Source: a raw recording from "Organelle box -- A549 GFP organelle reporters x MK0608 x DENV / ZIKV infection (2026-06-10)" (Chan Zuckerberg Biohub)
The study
Live human A549 lung adenocarcinoma cells carry one GFP organelle marker and one mCherry virus reporter. They are left uninfected or infected with the virus matching the reporter, and given MK-0608 (an inhibitor of viral genome replication) or its solvent DMSO. With this marker the conditions filmed are uninfected or dengue-infected, each with DMSO or 30 µM MK-0608.

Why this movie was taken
It is one field of well 07, uninfected with DMSO, the control without virus or drug; other fields of this well may overlap it. Top left: GFP-G3BP1, a stress-granule marker (maximum projection, perhaps not the cells' whole depth). Top right: label-free phase, one plane. Bottom left: mCherry pAL40, a dengue infection sensor; from general knowledge, such sensors are anchored in the endoplasmic reticulum and move to the nucleus when cut by viral protease. Bottom right: merge, GFP green, mCherry magenta. Spinning-disk confocal, 0.352 µm per pixel. Only 4 frames, at 0, 6, 12 and 18 h after the first, so cells can move, divide or detach unseen. Fixed contrast, gamma 0.7; bright parts may saturate. No correction for bleaching, drift or focus.

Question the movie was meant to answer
Without virus or drug, how are G3BP1 and the sensor distributed in the cells, and do these or the cell layer change over 18 h?

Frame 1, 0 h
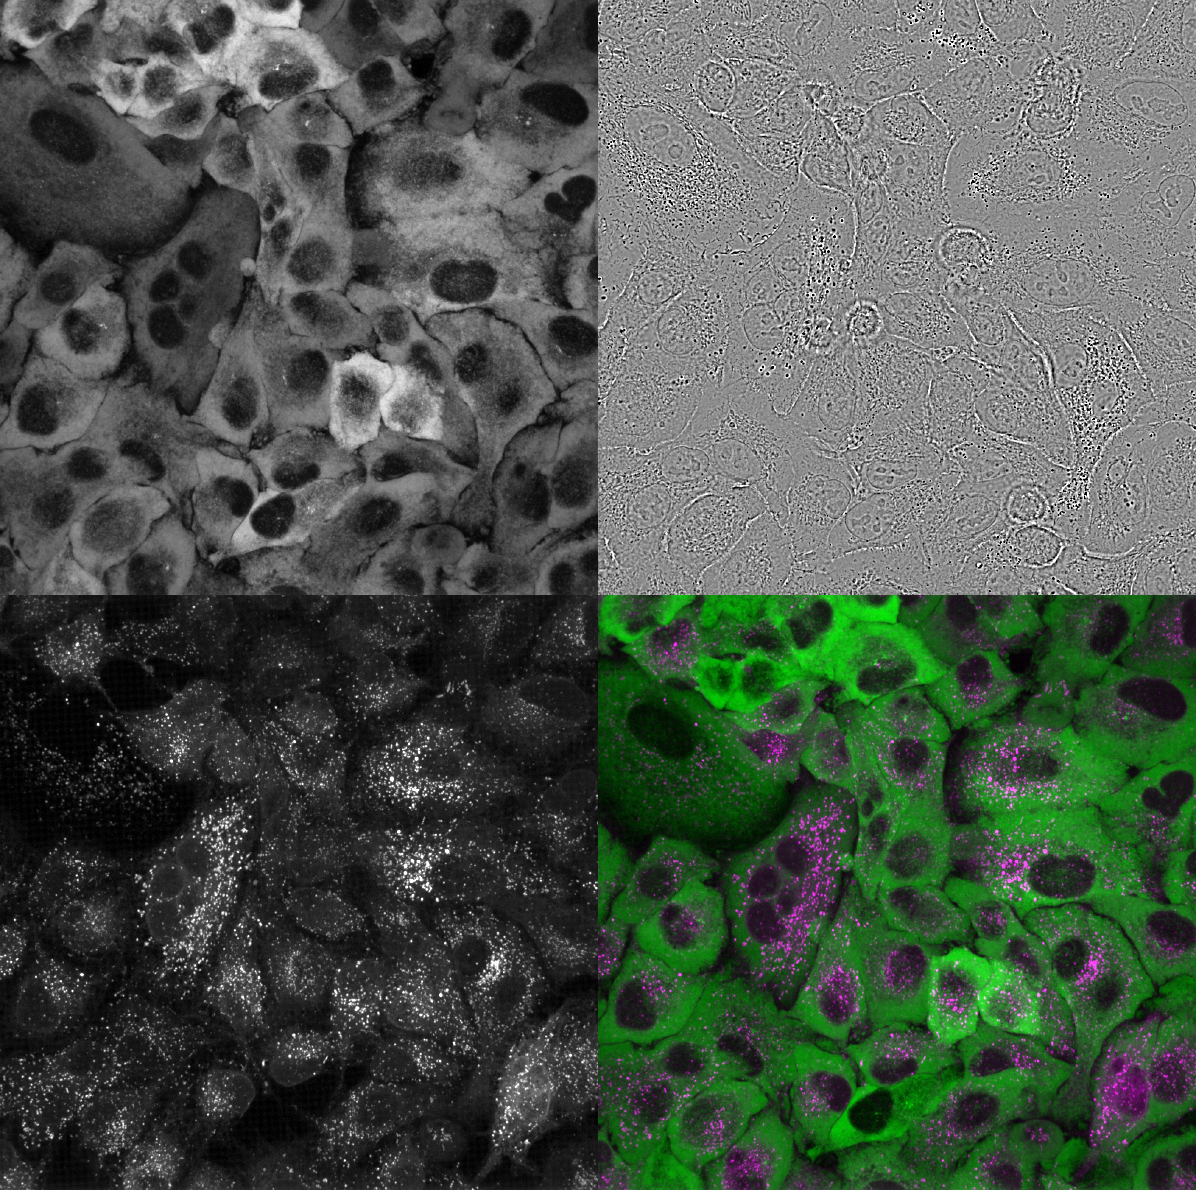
These A549 cells form a nearly confluent epithelial layer that is already dividing, and with no virus or drug they show the resting state of both reporters. G3BP1 is an RNA-binding protein that, in other work, stays closed and dispersed until stress frees mRNA in the cytosol, when it condenses with that RNA into stress granules [PMC13036192]. Here it fills the cytoplasm smoothly and is largely kept out of the nuclei, with only a few fine specks in some cells, so there is no widespread stress-granule response. Its level varies severalfold between neighbours, probably from unequal reporter expression.

The dengue sensor should stay tethered to the ER without viral protease. A faint cytoplasmic haze, with rims around some nuclei, fits that, but the brightest signal sits in puncta clustered beside nuclei. These are probably lysosomes or related compartments, where mCherry stays fluorescent [PMC3931630], though no marker here confirms it. Over most nuclei the sensor is no brighter than the nearby haze; one bright cell near the lower right edge has diffuse signal around its nuclear region, which a projection cannot clearly place inside the nucleus.

Two rounded cells look mitotic: in one, G3BP1 is excluded from a narrow bar like a metaphase plate, and in the other from a compact patch inside paler cytoplasm. Other rounded bodies in phase show no matching rounded G3BP1 cell, so they may be dead or lie above the layer. One cell is very large, and another contains several nuclei or nuclear lobes, suggesting failed division or fusion.

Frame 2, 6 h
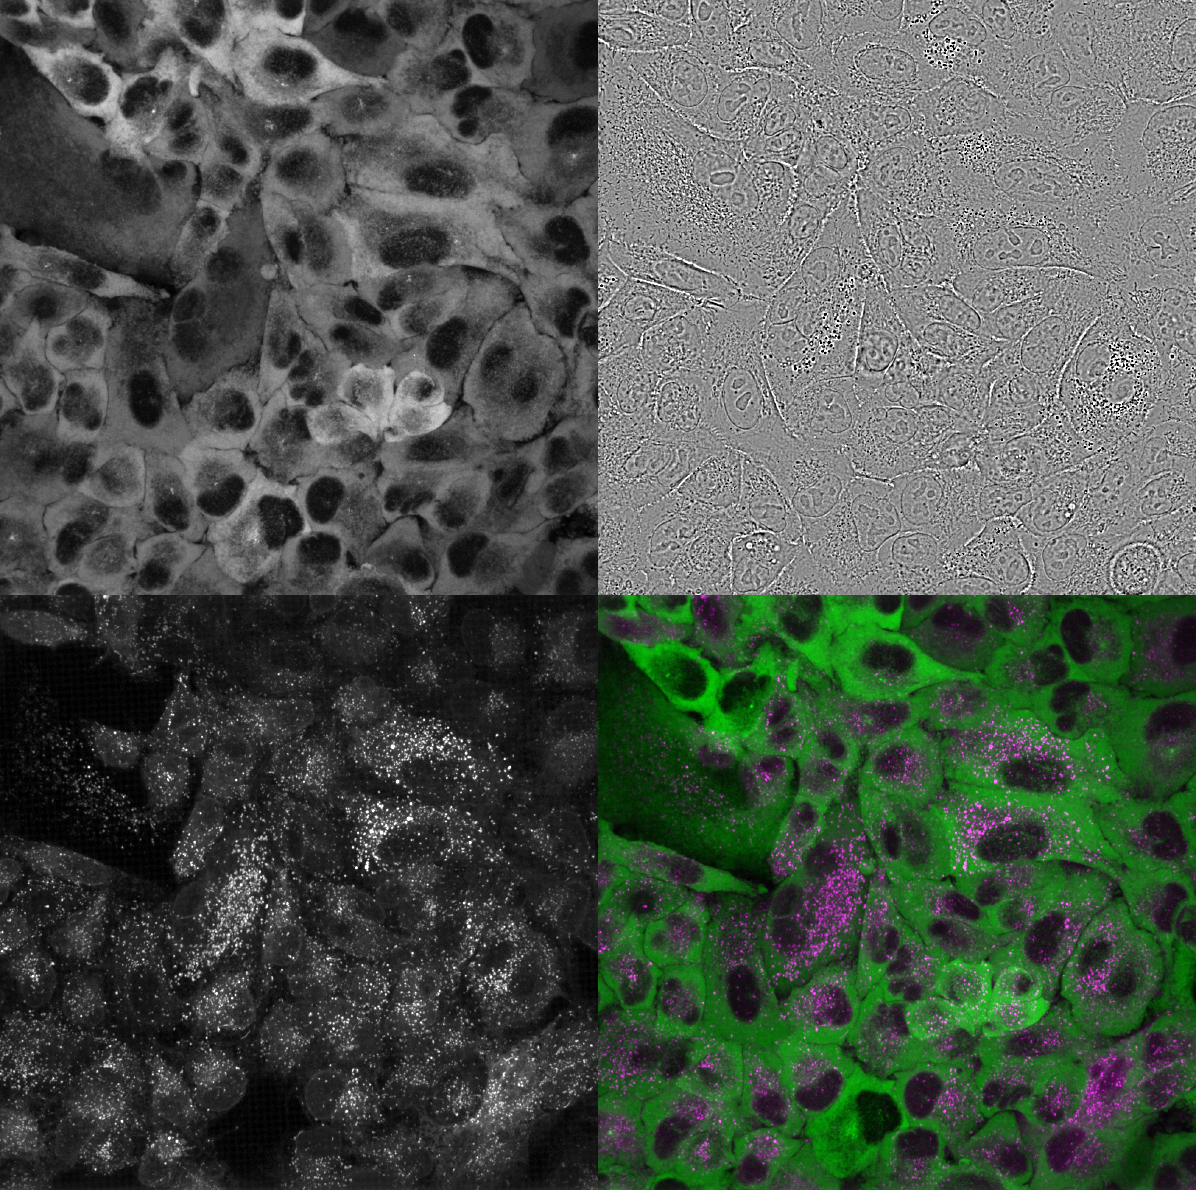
The layer keeps growing and rearranging without virus or drug, while both reporters stay in their resting pattern. Where two neighbours with high G3BP1 sat at 0 h, there are now about four smaller cells of similar brightness, which suggests that both divided unseen and passed the protein to their daughters. Most of the rounded cells seen earlier in phase are gone and the layer is more crowded with small cells. Since two of them looked mitotic, some probably finished division and flattened, though detachment cannot be excluded. A newly rounded cell at the lower edge holds G3BP1 evenly with no nuclear void, which would fit nuclear envelope breakdown or early detachment.

G3BP1 remains smooth in the cytoplasm with only sparse specks, so translation is probably not broadly stalled. The sensor still clusters in puncta beside nuclei, and over most nuclei it does not exceed the nearby haze, giving no sign of widespread cleavage. The multinucleate cell keeps its dense puncta as it shifts, so this store lasts for hours, perhaps in slowly clearing lysosomes. Another cell with high G3BP1 has almost no sensor, which suggests that the two reporters are expressed independently. The giant cell's nucleus is now faint near its edge, where smaller cells crowd or overlap it.

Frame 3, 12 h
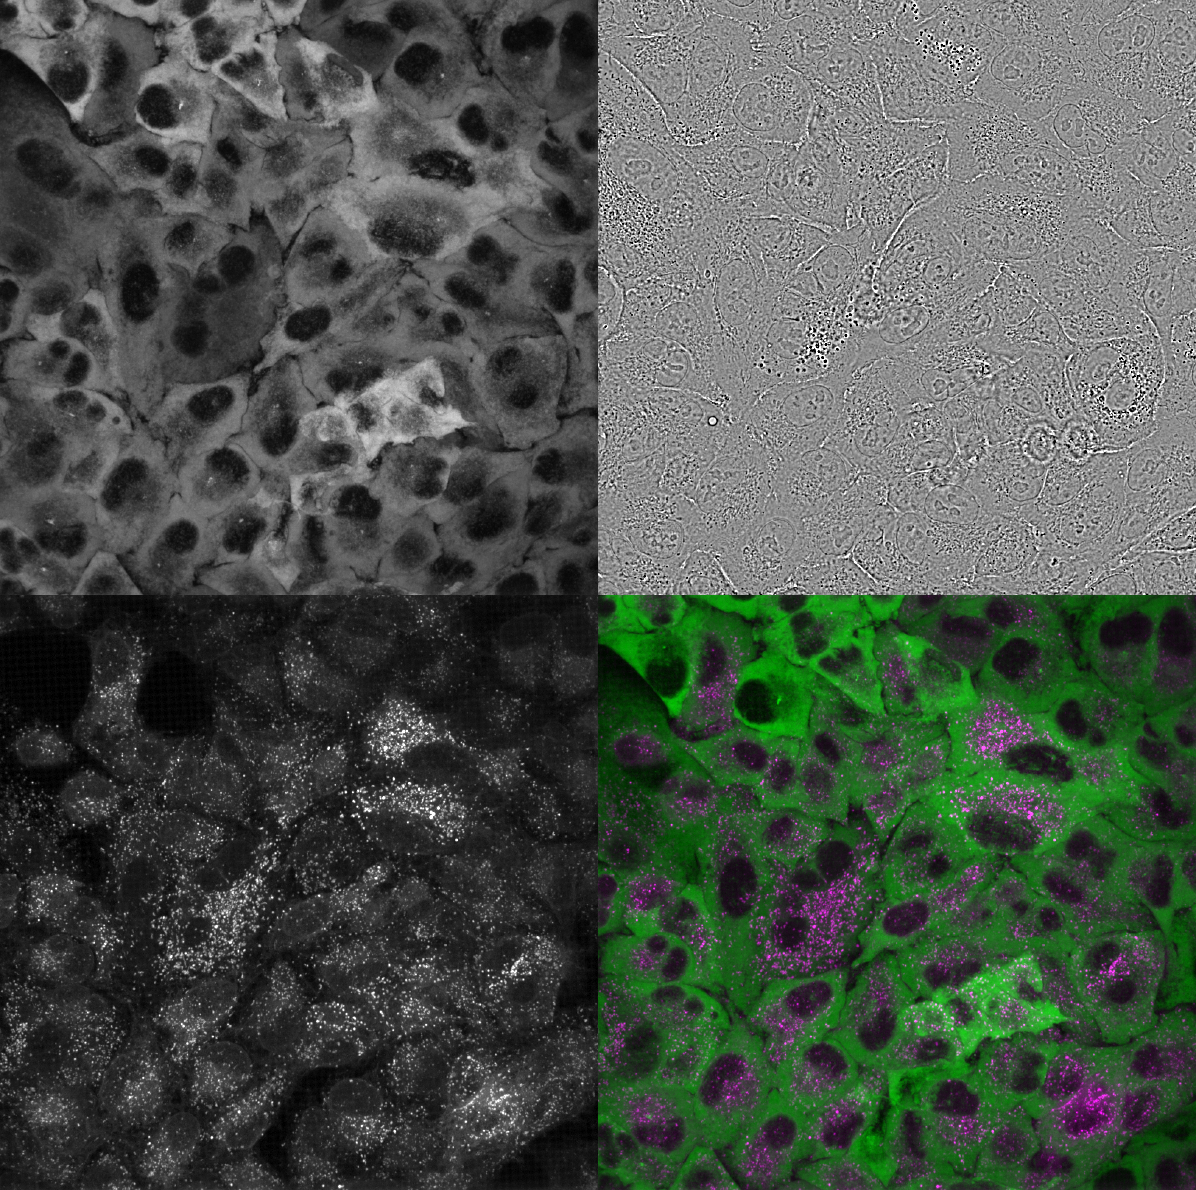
The uninfected layer keeps reorganising, with cells spreading and squeezing past one another while both reporters stay at rest. The small, high-G3BP1 cells, compact at 6 h, now lie flatter with angular, pointed edges, and the group covers about a quarter to a half more area. This fits daughters re-spreading after division and supports the earlier reading. Neighbours now occupy much of the giant cell's former area, so it has probably moved partly out of view or under them. A pair of rounded bodies in phase has no matching rounded cells in G3BP1, so these are more likely dead or loosely attached cells above the layer than new daughters.

Two large cells, whose sensor puncta already lay mostly to one side of the nucleus, keep that polarity, and in one the puncta have drawn into a tighter clump. That is expected if lysosomes are pulled toward the microtubule-organising centre, though that is a guess. The nucleus of this cell now looks creased, which could be folding or early chromatin condensation. The multinucleate cell is more compact, with its separate nuclei clearer than at 6 h. G3BP1 still forms no widespread granules and the sensor over most nuclei does not exceed the nearby haze, so crowding has not visibly triggered stress-granule assembly or sensor release.

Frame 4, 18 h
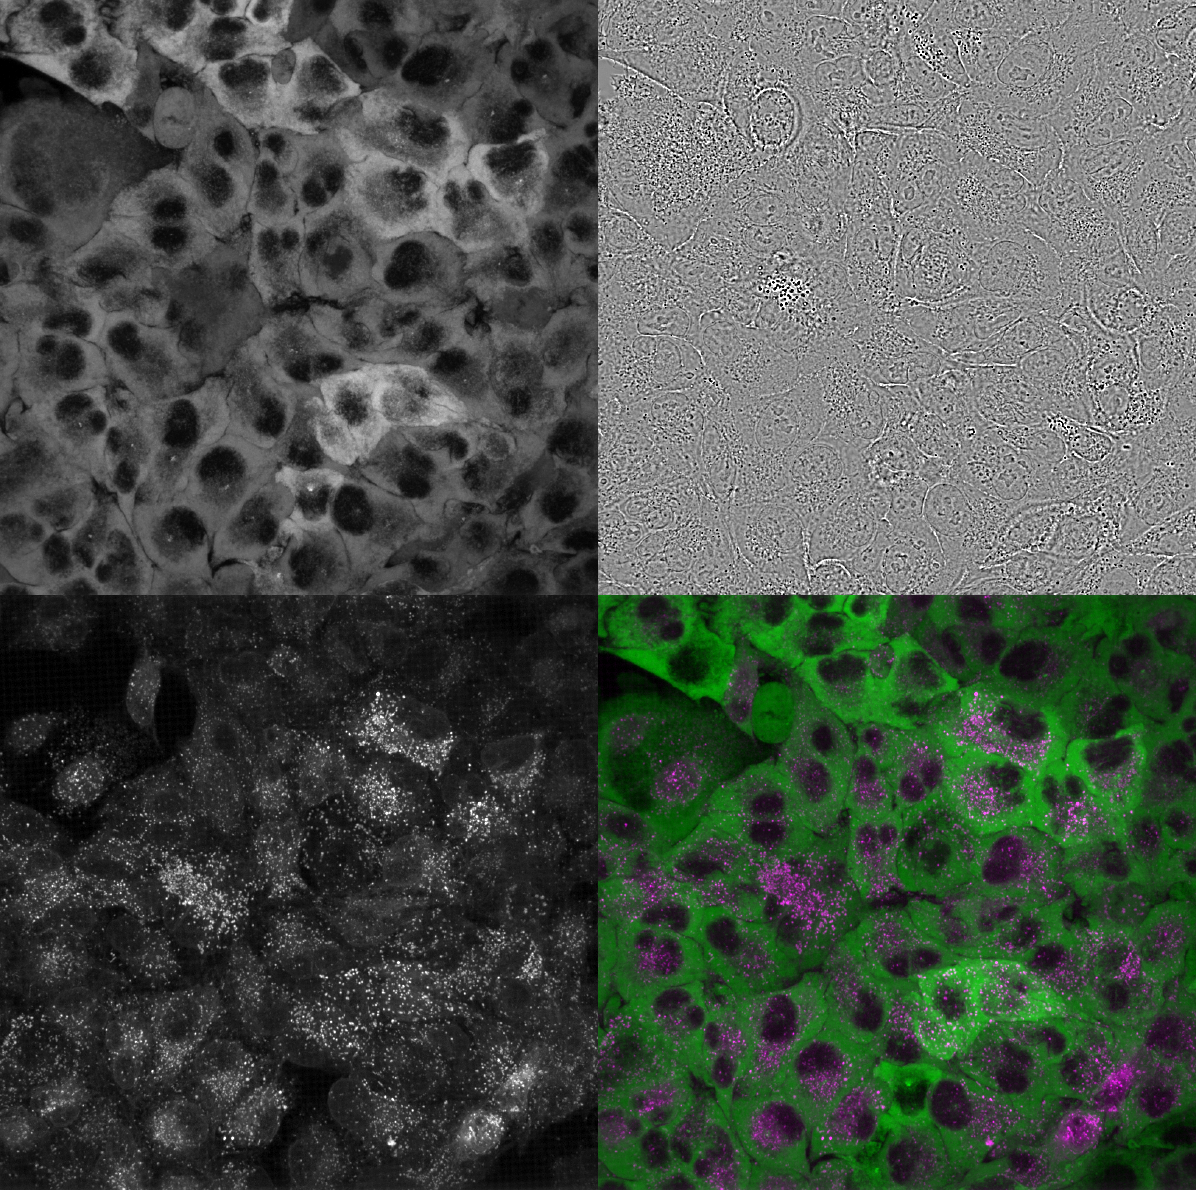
The uninfected layer is still proliferating at 18 h, and mitosis is again visible, as it was at 0 h. One rounded cell has a dark bar across its middle in G3BP1, matching a metaphase chromosome plate that excludes the protein after nuclear envelope breakdown. A larger cell with a compact, irregular dark shape inside paler cytoplasm is probably mitotic too; a small oval body with a dark patch is less certain. None shows obvious stress granules.

Where the two large, puncta-rich cells lay, about four smaller G3BP1-rich cells hold sensor puncta. Both probably divided and shared out their puncta, though migration could contribute; the crease at 12 h could then have been early chromatin condensation. The multinucleate cell has contracted or been overlapped, packing its puncta together, while a dim giant cell again spreads where the earlier one lay, with small sensor-positive cells over it. The pair of rounded bodies seen in phase is no longer in place.

G3BP1 remains smooth and the sensor does not gather in most nuclei. Mean G3BP1 signal is about a sixth lower than at 0 h, and the brightest sensor puncta are dimmer, which bleaching or dilution in a growing layer could explain. Thus, over 18 h, the layer divides and crowds without a widespread stress-granule response or sensor release, the baseline for infected wells.

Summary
These A549 cells form an epithelial layer that keeps growing without virus or drug. G3BP1 is known to stay dispersed until stress frees mRNA in the cytosol [PMC13036192]. It stays largely smooth from 0 to 18 h, with sparse specks that become no more common, so most cells are probably not broadly stressed. The dengue sensor gives a faint cytoplasmic haze with some nuclear rims, as expected for an ER-tethered protein, and many puncta beside nuclei that are probably degradative compartments.

The layer changes more than the reporters do. Mitotic-looking cells, with G3BP1 excluded from a plate-like bar, appear at both 0 and 18 h, and an approximate count rises from about 70 nuclei to nearer 100. By 6 h, about four small cells replace two high-G3BP1 neighbours, probably their daughters. They look flatter at 12 h, but only two or three are distinct at 18 h, so their lineage is uncertain. One puncta-rich cell has a creased nucleus at 12 h, perhaps folding or early chromatin condensation, and by 18 h smaller puncta-rich cells occupy that area. A large, dim cell again lies where the giant cell was, so that cell probably persisted.

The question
The movie answers the question partly. All four frames show cytoplasmic G3BP1 largely kept out of nuclei, without widespread granules, and sensor in haze and perinuclear puncta, with the signal over most nuclei no brighter than the nearby haze. In an infected, DMSO-treated field of the same dataset, by contrast, sensor fills many nuclei and G3BP1 granules multiply by 18 h. From 0 to 18 h neither reporter changes place broadly, but both change in level: mean G3BP1 signal falls by about a sixth and the brightest sensor puncta by about a fifth, while mean sensor holds steady. Two other fields of this well behave similarly, so bleaching or dilution by growth may contribute. The layer gains smaller, more crowded cells, and sensor puncta regroup in individual cells.

Six-hour gaps could hide brief stress granules, and they leave most divisions, migration and losses to inference. Projection leaves nuclear sensor uncertain in a few bright cells. Without an ER or lysosome marker, the sensor's compartments remain unproven, and fields of one well cannot represent all controls.

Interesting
1. The multinucleate cell's sensor puncta lie where phase shows dense granules in all four frames. A binucleate cell breaks the rule: its phase granules surround both nuclei, while much of its sensor sits in a compact cluster beside or between them. The sensor may collect in lysosomes or, since A549 cells resemble alveolar type II cells, in lamellar bodies. Confidence is moderate for vesicles and low for identity. LysoTracker, LAMP1 or ABCA3 staining and lysosome inhibition could test this.

2. The sensor is very bright, with diffuse signal over the nuclear region, in a cell at the lower right at 0 h. Bright cells remain there, two of them at 18 h. Overexpression or leakage could mimic infection, and the pair may be daughters. A related ER-anchored sensor did not build up in uninfected nuclei [PMC9640912]. Confidence is low. Z-stacks with a nuclear stain, frequent imaging and an uncleavable sensor would help.

3. The giant and multinucleate cells persist with dim G3BP1, and smaller cells overlap the giant. Failed division or fusion could make them. Dimness could mean low expression or thin, spread cytoplasm. Confidence is moderate for persistence and low for cause. Lineage imaging, DNA content and volumetric G3BP1 measurement could separate these explanations.

